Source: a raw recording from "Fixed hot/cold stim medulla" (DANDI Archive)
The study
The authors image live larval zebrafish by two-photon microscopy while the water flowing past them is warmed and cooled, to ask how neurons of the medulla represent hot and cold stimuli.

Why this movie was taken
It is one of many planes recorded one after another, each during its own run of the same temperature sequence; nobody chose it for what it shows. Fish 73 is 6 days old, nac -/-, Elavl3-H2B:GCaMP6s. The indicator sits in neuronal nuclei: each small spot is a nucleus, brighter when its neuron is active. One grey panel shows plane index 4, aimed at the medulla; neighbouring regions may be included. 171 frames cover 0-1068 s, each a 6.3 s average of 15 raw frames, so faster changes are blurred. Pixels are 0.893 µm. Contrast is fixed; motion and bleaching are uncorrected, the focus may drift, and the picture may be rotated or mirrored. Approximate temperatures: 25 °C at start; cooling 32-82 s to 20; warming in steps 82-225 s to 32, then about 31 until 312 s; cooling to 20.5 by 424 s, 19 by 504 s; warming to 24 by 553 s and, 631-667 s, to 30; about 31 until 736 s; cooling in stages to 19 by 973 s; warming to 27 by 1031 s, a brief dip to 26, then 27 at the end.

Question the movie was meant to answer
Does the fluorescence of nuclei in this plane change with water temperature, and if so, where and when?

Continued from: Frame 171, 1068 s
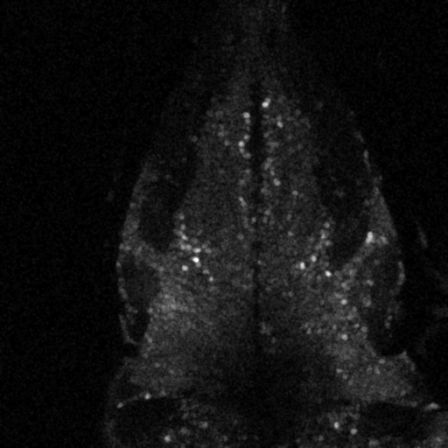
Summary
From other work, sensory neurons detect water temperature and pass it to hindbrain circuits. Here, neurons in two lateral clusters near the broad end, and midbrain cells at the rostral border, brightened during each cooling (44–82 s, 346–430 s, and weakly from 754 s then strongly at 880–924 s). Lateral margins and scattered neurons between the neuropil pockets and the midline joined (about 57–75, 396–415 and 892–917 s), usually a little after the clusters, and the midline chains brightened last. As the water stayed cold, midbrain, margin and some medial cells lost up to half their response, while many cluster neurons stayed bright until warming began (about 504 and 973 s), then dimmed within about 10–30 s.

A second, episodic drive was superimposed: rows beside the pockets, medullary edges and parts of the clusters brightened together within one or two frames at 6, 126, 578 and 1043 s, and repeatedly in both warm periods. These are probably arousal or swim attempts, often with tissue displacement. The rows' rises in warm water coincided with such episodes; the curved row then stayed bright for up to a minute or more. Nuclear calcium signals lag firing, so onsets are approximate.

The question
Yes for cooling, uncertain for warming. About 155 of 551 nucleus-sized spots brightened by at least a fifth in all three coolings. The clearest are the lateral clusters and midbrain cells (bright at 75–82, 383–430 and 917 s; dim by 101–107, 528 and 1005 s), with lateral margins and scattered medial neurons. The midline chains and outer-rim group also rose in each cooling and faded slowest, but they are more affected by focus. Another plane of this fish and planes from two other fish also contain many cooling-recruited nuclei. Warm responses are less secure: the rows follow shared episodes, fire at steady temperature (19 and 578–628 s), and the curved row went dark in the first warming. A single nucleus between one cluster and the midline is the best candidate for responding to rising temperature.

The tissue slid by 1–2 µm in step with temperature, so an accompanying depth shift may mimic tuning in some cells. It does not explain the clusters, whose brightness differs about threefold between cooling (383 s) and warming (107 s) at nearly the same temperature and in-plane position. Slower indicator decay in the cold may exaggerate cooling responses. With three cycles and no behaviour record, rate versus level remains unsettled.

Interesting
1. Cluster activity depends on thermal history. Many cluster neurons were bright near 25 °C during cooling (383 s) but nearly dark near 21–22 °C during warming (528 s). After the first cooling they fell below their earlier level at the same temperature (113 s against 31 s), as if warming suppressed them. They may combine cold level with direction of change, or compare with recent temperature. Fairly sure; matched ramps with long holds and volumetric imaging would test it.

2. Shared bursts are commoner in warm water. Of about 18 episodes, 11 fell within roughly 300 s at 29 °C or above and none within roughly 230 s below 22 °C. A neighbouring plane of this fish showed abrupt changes mostly above 26 °C, but another fish did not. Freely swimming larvae also lengthen the pauses between swim bouts in cold water (PMC8456632). The rows may therefore report a motor state that warmth promotes, rather than warmth itself. Moderately sure; tail recordings, or imaging paralysed fish, would test it.

3. One nucleus may signal warming out of the cold. It lit up at 101–107, 521–553 and 999–1011 s and went dark as each of the two later fast warmings ended, yet stayed dark during warming from 24–25 °C upward. It also flickered in the warm hold (258–283 s) and weakly near 440 s, so confidence is low; repeated rewarming steps from different starting temperatures would test it.

